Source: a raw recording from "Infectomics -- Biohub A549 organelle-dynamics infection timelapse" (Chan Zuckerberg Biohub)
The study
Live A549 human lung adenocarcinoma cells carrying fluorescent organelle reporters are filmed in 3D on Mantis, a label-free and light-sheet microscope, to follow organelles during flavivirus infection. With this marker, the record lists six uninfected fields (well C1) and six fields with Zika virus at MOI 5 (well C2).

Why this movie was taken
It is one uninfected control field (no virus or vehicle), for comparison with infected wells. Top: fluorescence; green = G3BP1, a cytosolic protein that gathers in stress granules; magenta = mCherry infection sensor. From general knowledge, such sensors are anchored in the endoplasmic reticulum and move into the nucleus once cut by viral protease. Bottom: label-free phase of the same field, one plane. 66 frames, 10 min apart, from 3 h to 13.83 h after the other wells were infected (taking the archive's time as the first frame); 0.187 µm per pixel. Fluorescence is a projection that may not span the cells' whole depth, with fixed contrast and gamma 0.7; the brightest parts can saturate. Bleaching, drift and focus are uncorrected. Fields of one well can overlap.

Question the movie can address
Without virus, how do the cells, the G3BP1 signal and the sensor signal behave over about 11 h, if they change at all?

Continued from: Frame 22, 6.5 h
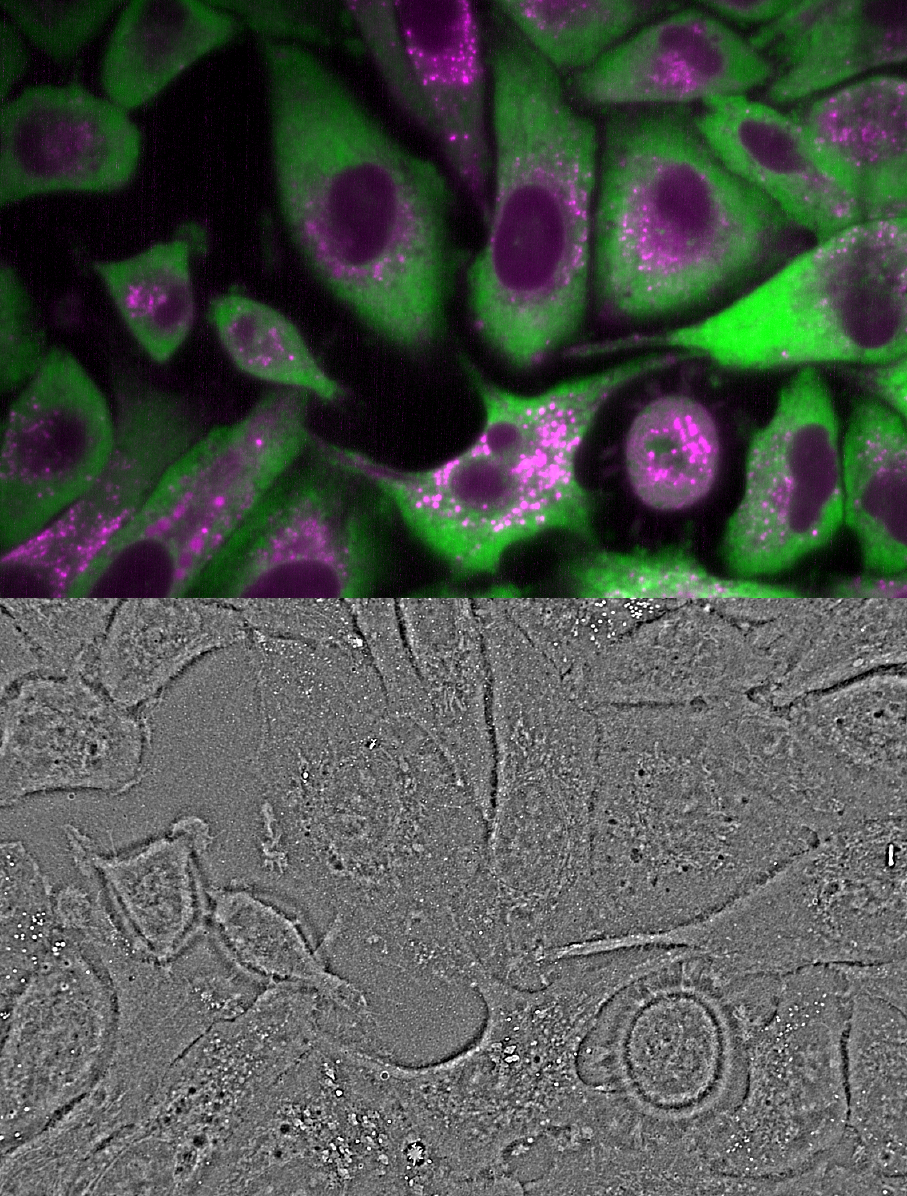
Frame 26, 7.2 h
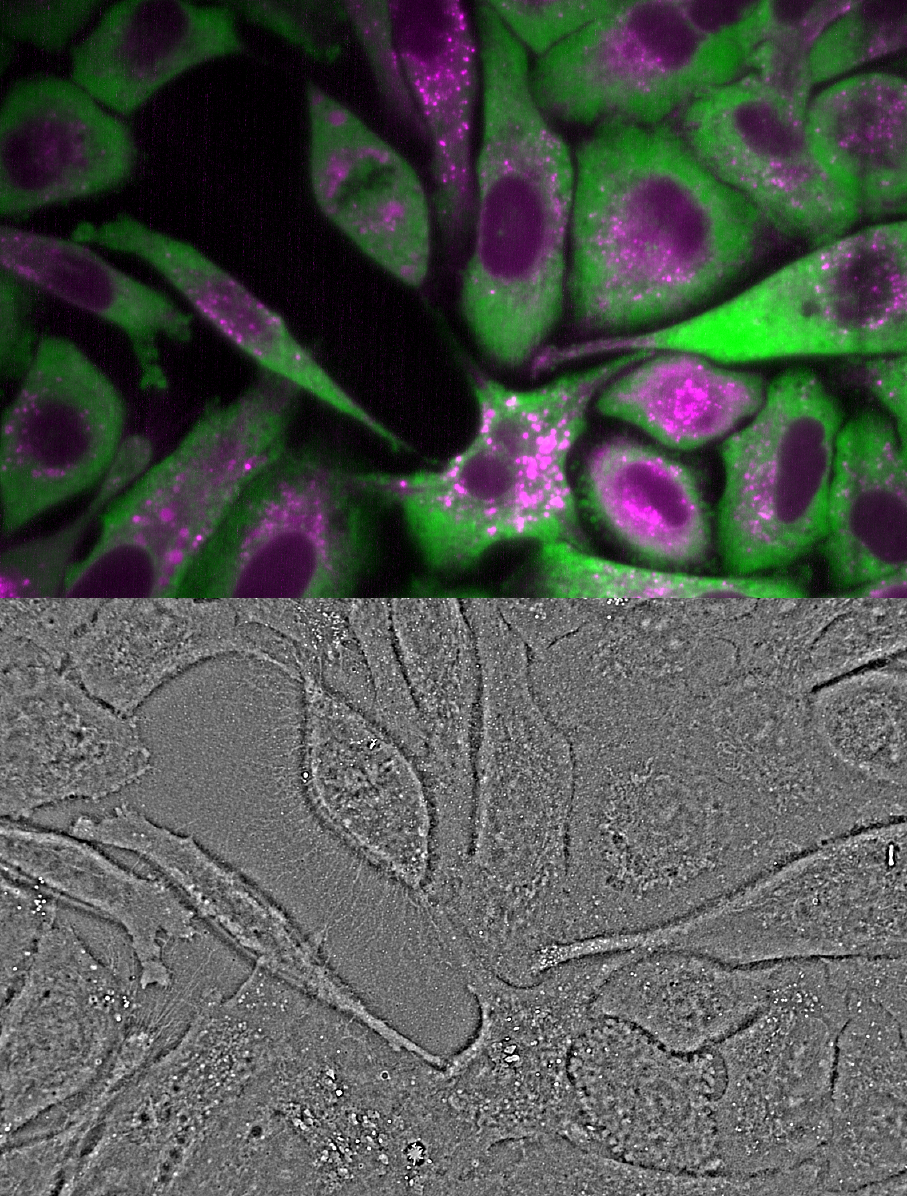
Division continues in these uninfected cells. The beaded cell, in prometaphase at 6.5 h, is already two daughters at 6.7 h. Both respread, and by 7.2 h the lower one has an oval, G3BP1-poor nucleus whose sensor is about 0.6 of that in the surrounding cytoplasm, close to the half seen in its parent. Sensor is therefore not concentrated there; a small soluble mCherry pool, or light from cytoplasm above and below, could give this level without viral protease. Massed puncta cover the upper daughter's nucleus. Beads reappear around the lower daughter from 7.0 h, so they are not a sign of death.

The long cell above the gap still has an intact nucleus at 7.0 h, but by 7.2 h it has drawn in to a lemon shape, leaving radial retraction fibres on the substrate. Its irregular G3BP1-poor bar between two sensor clusters is probably condensed chromosomes gathering on a spindle.

The lower gap cell's daughters elongate and part, one reaching the overloaded cell by 6.8 h. There, the possible micronucleus excludes G3BP1 less clearly, perhaps from rupture or overlying cytoplasm. At the upper edge, a second nucleus has come to lie against that of the cell that respread at 6.5 h, either a sister pressed close or a late failure of cleavage. G3BP1 elsewhere stays diffuse.

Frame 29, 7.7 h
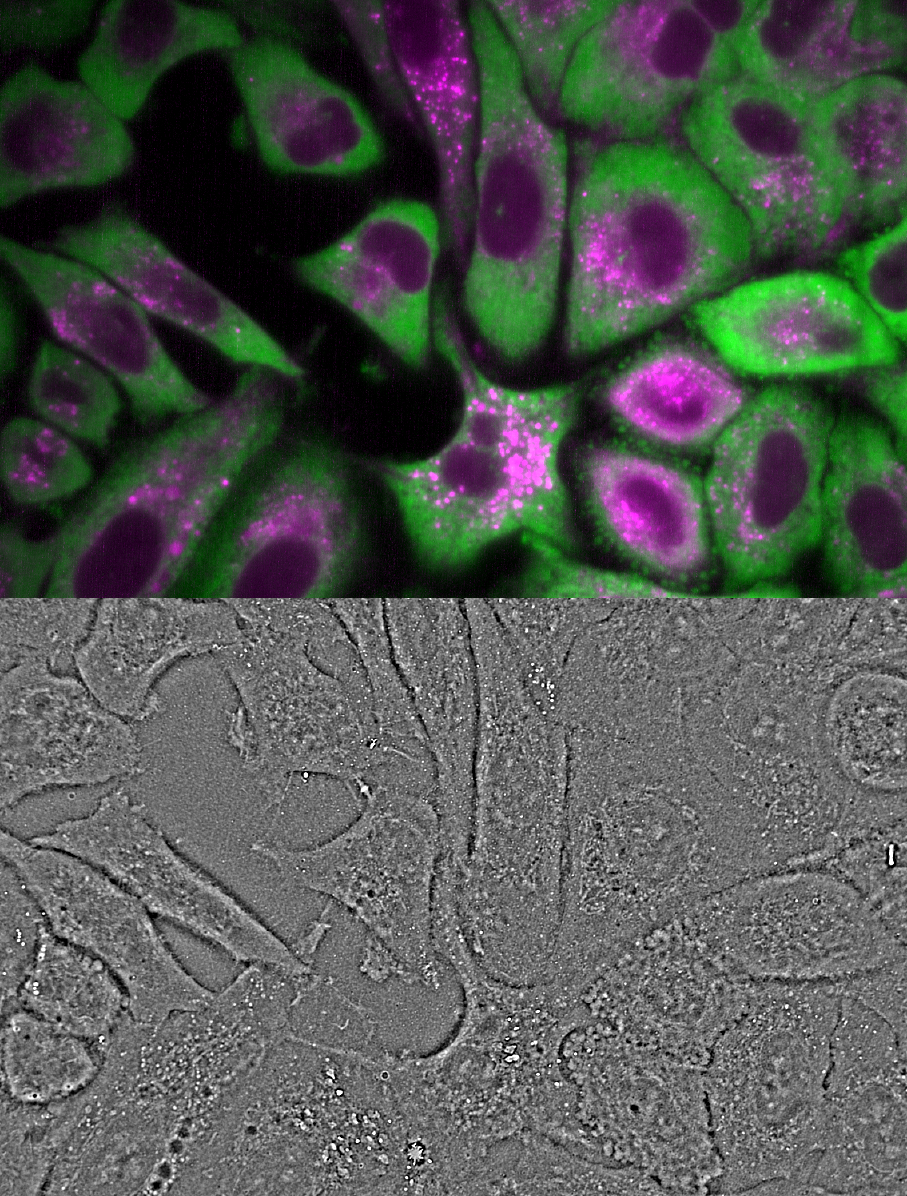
Three more of these uninfected cells divide within about half an hour, a burst that could be chance or partial synchrony from plating. The lemon-shaped cell above the gap is two daughters at 7.3 h, joined by a narrow bridge. By 7.7 h they are flat and motile, with G3BP1-free nuclei rebuilt and indented around sensor vesicles, probably near the centrosome. The G3BP1-bright cell with the long tail rounds by 7.3 h with split sensor clusters and is two cells at 7.5 h. A cell at the far left rounds by 7.3 h and is a pair by 7.7 h. G3BP1 forms no granules in any of them.

The beaded cell's upper daughter now has beads as well. As puncta thin over its nucleus, the sensor there falls from brighter than the cytoplasm at 7.2 h to about 0.8 of it, so overlying vesicles rather than import probably made it look filled. In the overloaded cell, the small round body again excludes G3BP1 clearly, which favours overlap over rupture. One daughter of the lower gap cell lets go of that cell and retracts its tail between 7.3 and 7.5 h.

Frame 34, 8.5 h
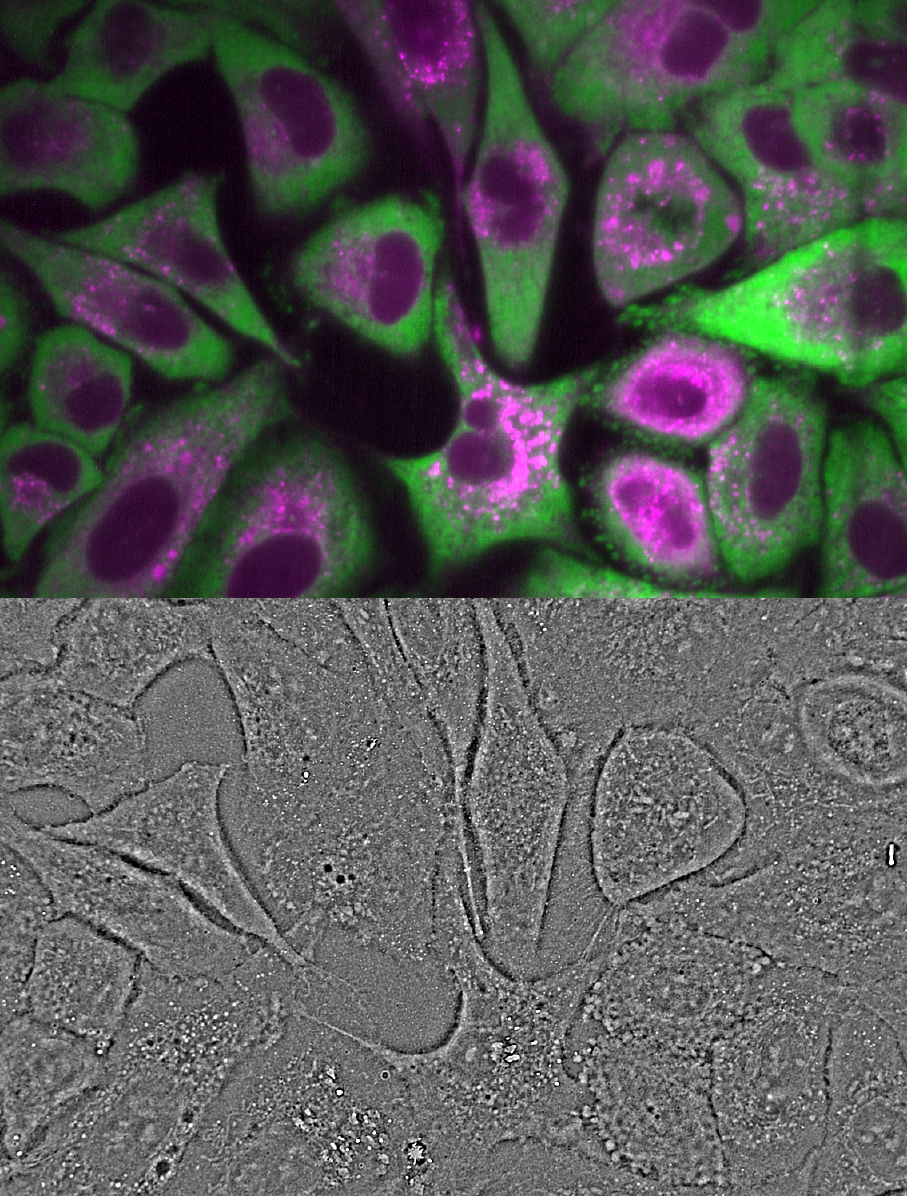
Another uninfected cell enters mitosis, and its neighbour may follow. The broad cell above the beaded pair stays spread, its sensor puncta massed beside the nucleus, until 8.2 h. By 8.3 h the puncta encircle a turned nucleus, perhaps as the centrosomes separate. By 8.5 h the cell has drawn in, baring substrate, and G3BP1 has entered the former nuclear area around an irregular dark ring, probably prometaphase chromosomes. Its sensor bodies look coarser but are probably membrane compartments clustering as before, while G3BP1 itself forms no granules.

The tall cell alongside also narrows by 8.5 h, its nucleus notched between sensor clusters, which suggests prophase.

Earlier daughters complete interphase recovery: the far-left pair is flat with G3BP1-free nuclei, and the G3BP1-bright daughter tapers into a process ending in G3BP1-filled beads. One spindle-shaped daughter of the lower gap cell ruffles at 8.2 h and becomes triangular, while thin lamellae cover more open substrate. Puncta leave the upper beaded sister's nucleus, baring sensor at half its cytoplasm's level, and crowd over the lower sister's, raising it to nearly 0.9. Such opposite swings fit vesicles shifting across the nuclei rather than a stable nuclear pool.

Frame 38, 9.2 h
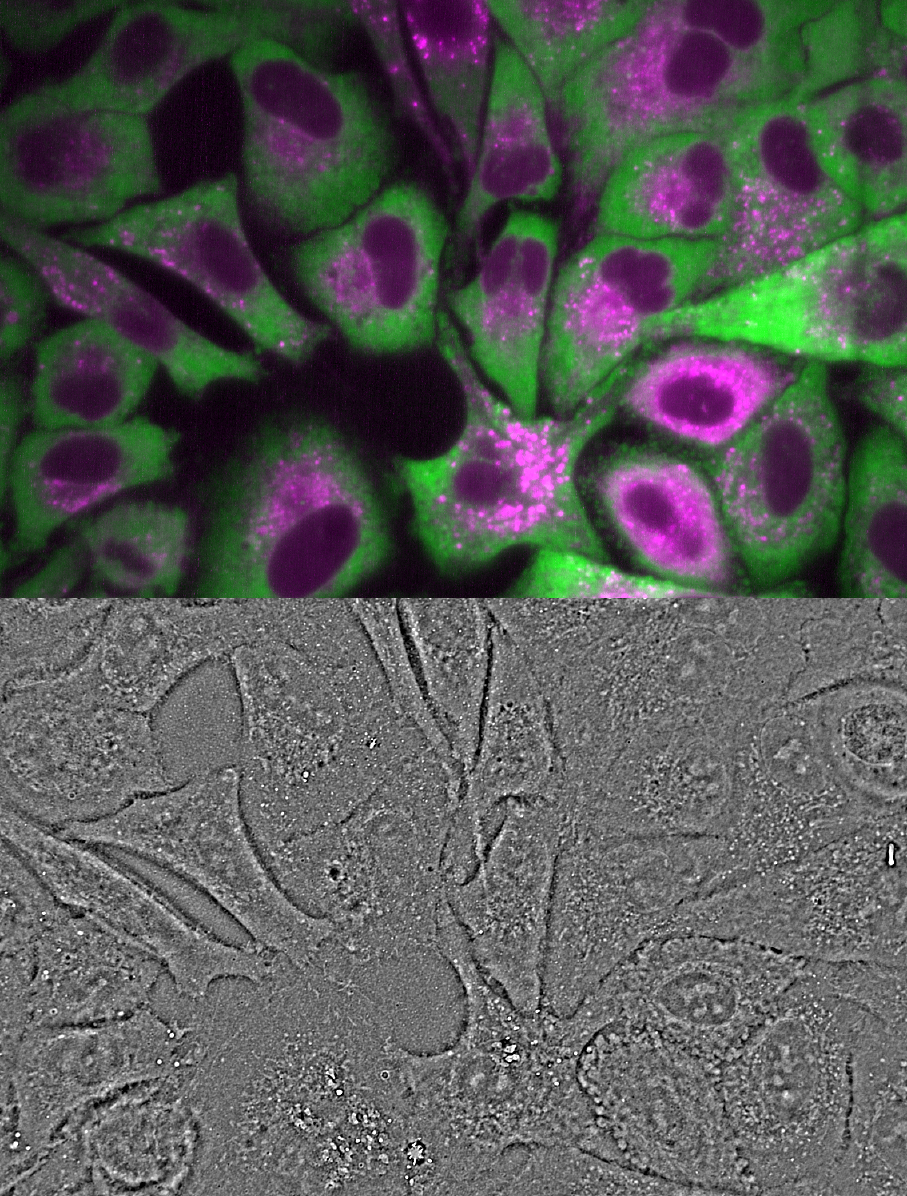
Both suspected divisions go through, and a third uninfected cell enters mitosis. The broad cell, in prometaphase at 8.5 h, is two daughters at 8.7 h, each with a G3BP1-poor chromatin bar and surrounded by blebs. Blebbing probably relieves cortical pressure as the furrow contracts, and it is gone by 8.8 h, when both have respread with G3BP1-free nuclei. The tall cell runs one frame later: rounded with a probable metaphase plate between sensor clusters at 8.7 h, paired across a narrow bridge at 8.8 h, flattened by 9.2 h. The new nuclei become indented or lobed around sensor vesicles.

The large lower-left cell is spread at 8.8 h and has contracted by 9.0 h, leaving strands and losing its nuclear boundary. At 9.2 h a smaller rounded body there, with small blebs at its margin, holds a G3BP1-poor chromatin bar. It could be at metaphase, or already one of two daughters with its sister below the frame. Its rounding enlarges the gap.

Puncta leave the lower beaded daughter's nucleus, whose sensor falls from about 0.9 to half of the cytoplasm's, and the sister's is at about 0.4; both are dim once uncovered. The overloaded cell's small body fades again, perhaps beneath cytoplasm. G3BP1 forms no clear granules.

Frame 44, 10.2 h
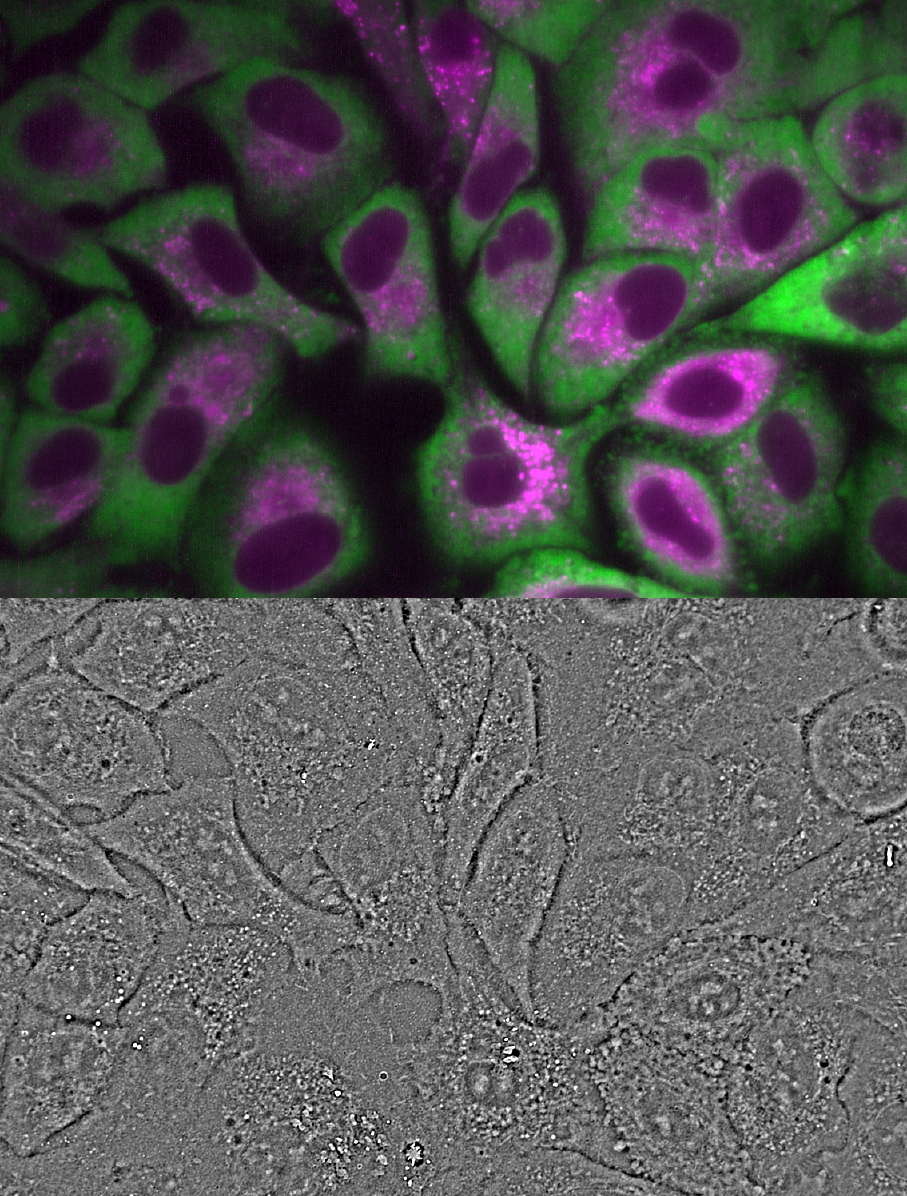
The uninfected cells turn from dividing to respreading. The lower-left cell, with its chromatin bar at 9.2 h, is already flattening at 9.3 h with a single smooth nucleus of about 70 µm². By 10.2 h this has grown to about 130 µm², no larger than that of a broad-cell daughter. Such a quick rebuild at an ordinary size suggests one of two daughters, the sister lying beyond the frame, rather than failed cytokinesis. From 9.7 h a small G3BP1-free body lies beside the nucleus, perhaps a micronucleus from a lagging chromosome. A sensor-rich narrow cell at the upper edge rounds by 9.5 h, and a smaller cell with a nucleus respreads there from 9.7 h, a probable division with the other daughter out of view.

Recent daughters smooth their lobed nuclei, one within about 30 minutes, probably as nuclear import and lamina assembly re-expand them. Cells also spread over the gap, leaving little bare substrate by 10.2 h, while one of the lower gap cell's daughters withdraws from it.

The overloaded cell gathers its sensor bodies to one side, clearly exposing its small G3BP1-free body again; this favours overlap over rupture for the earlier fading. Both beaded sisters keep nuclei dimmer in sensor than their cytoplasm.

A rounded upper-right cell keeps a grainy nucleus with G3BP1 at about a fifth of its cytoplasm's level, so its envelope is probably intact and it is not in mitosis. G3BP1 stays diffuse.

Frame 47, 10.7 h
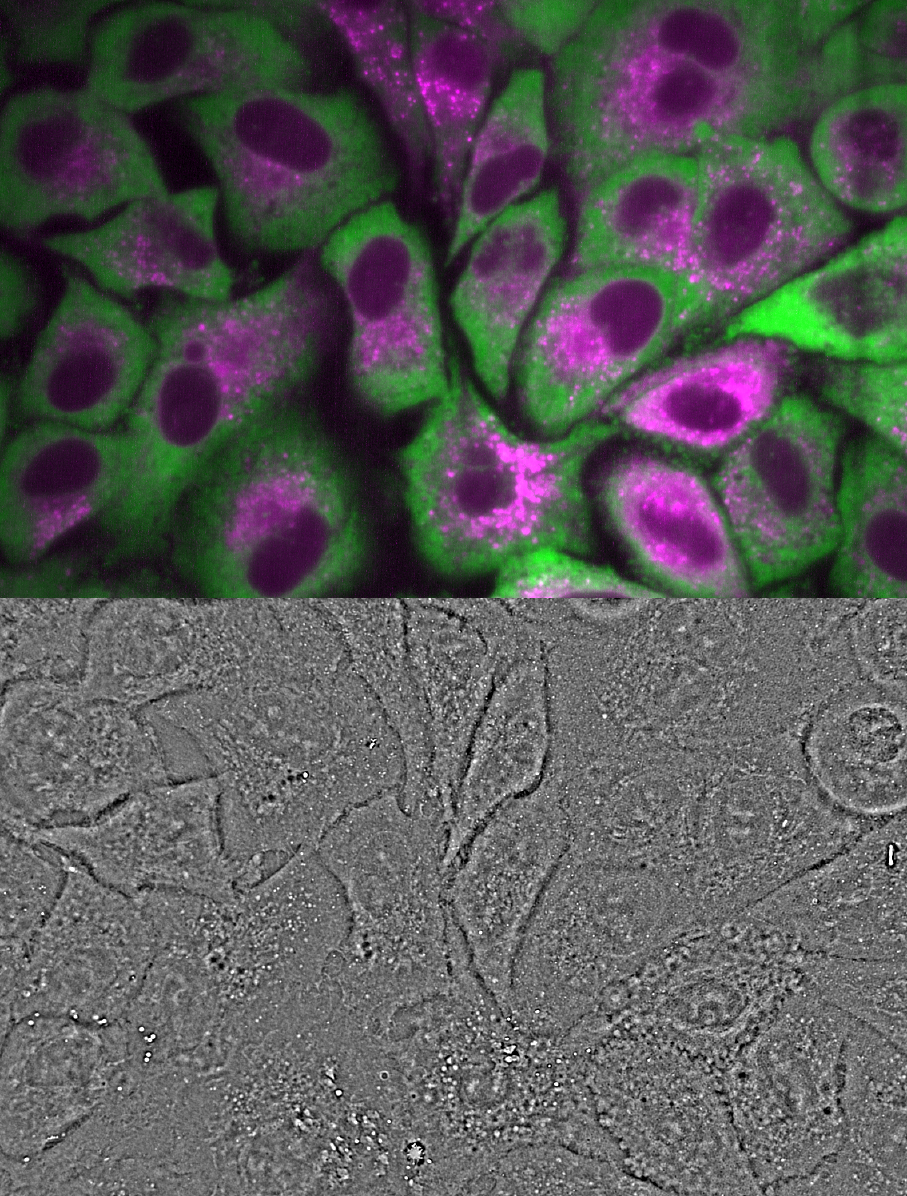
Crowding and migration now shape these uninfected cells more than division. The cell left of centre, with a long tail at 10.3 h, has lost it by 10.7 h, shifting its body and nucleus several micrometres toward the opposite process. That fits a rear adhesion giving way to myosin tension. The lower-left neighbour with the small G3BP1-free body moves up and extends sensor-rich cytoplasm into the vacated space. Its small body travels with the main nucleus, favouring a micronucleus or nuclear lobe over a chance overlap. In the central gap, a lamella nearly closes the last round patch of bare substrate.

The rounded upper-right cell becomes a smoother sphere, with puncta lying over an off-centre nucleus that still excludes G3BP1. That argues against mitotic entry; weakened adhesion or early death are possible.

Sensor puncta again cross the lower beaded sister's nucleus, probably lying over it or in a fold, so this is not evidence of nuclear import. G3BP1 forms no clear granules; its dimming on the left at 10.5 h reverses and is probably optical.

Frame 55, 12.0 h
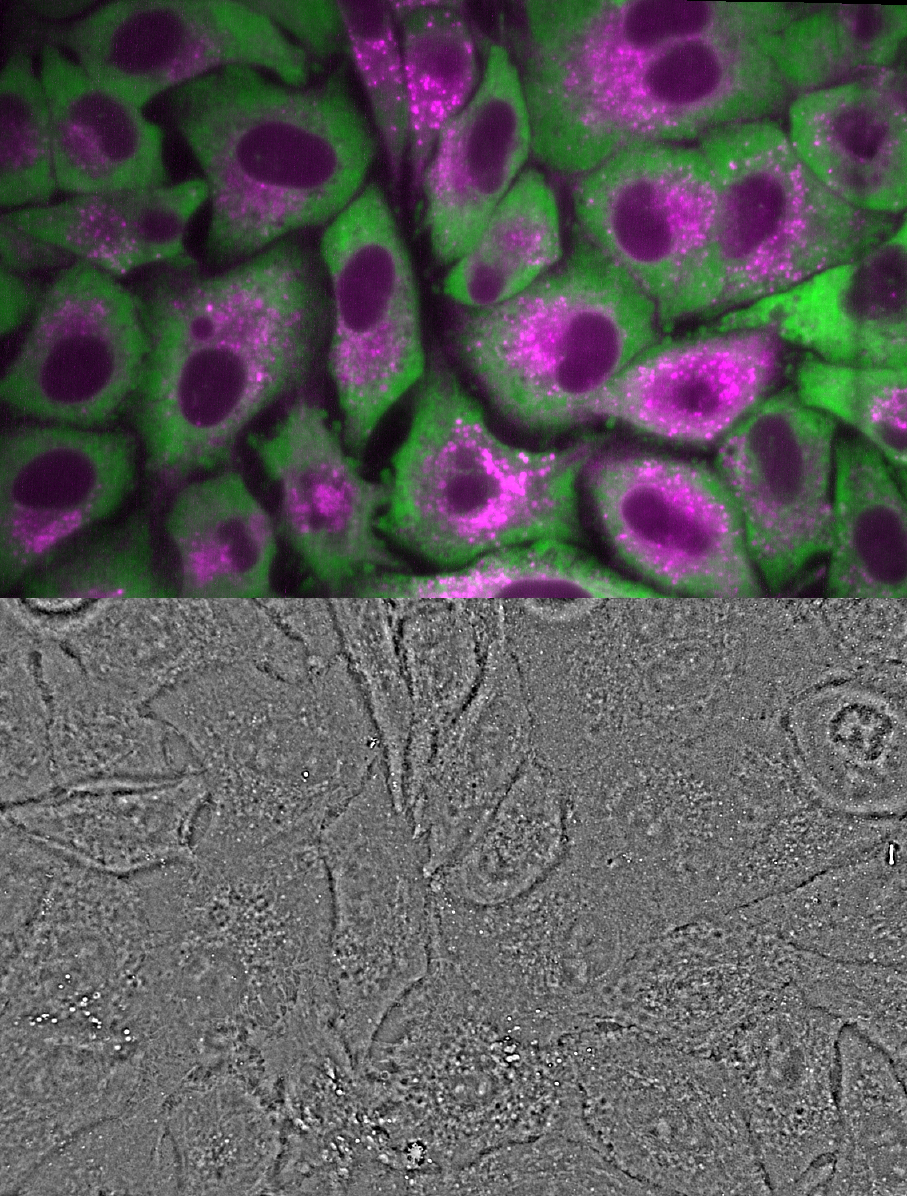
Two more uninfected cells divide, so proliferation continues as the layer crowds. The upper-left cell is still spread at 11.0 h, rounded around a G3BP1-poor bar at 11.2 h and two cells at 11.3 h; by 12.0 h both have respread with G3BP1-poor nuclei. The large cell below the former gap still has an intact nucleus at 11.5 h. At 11.8 h it is a sphere with radial retraction fibres and a G3BP1-poor bar, probably chromosomes, between sensor clusters. By 12.0 h each of two small daughters has a share of sensor.

The upper-right cell neither divides nor fragments, but its outline broadens by 12.0 h around a nucleus partly covered by puncta. That nucleus still excludes G3BP1, so mitotic delay is unlikely, and early death is less favoured.

The beaded sisters lose most of their beads, and their diffuse sensor signal dims while puncta stand out, probably because they flatten. The suspected micronucleus persists beside its nucleus. G3BP1 still forms no clear granules.

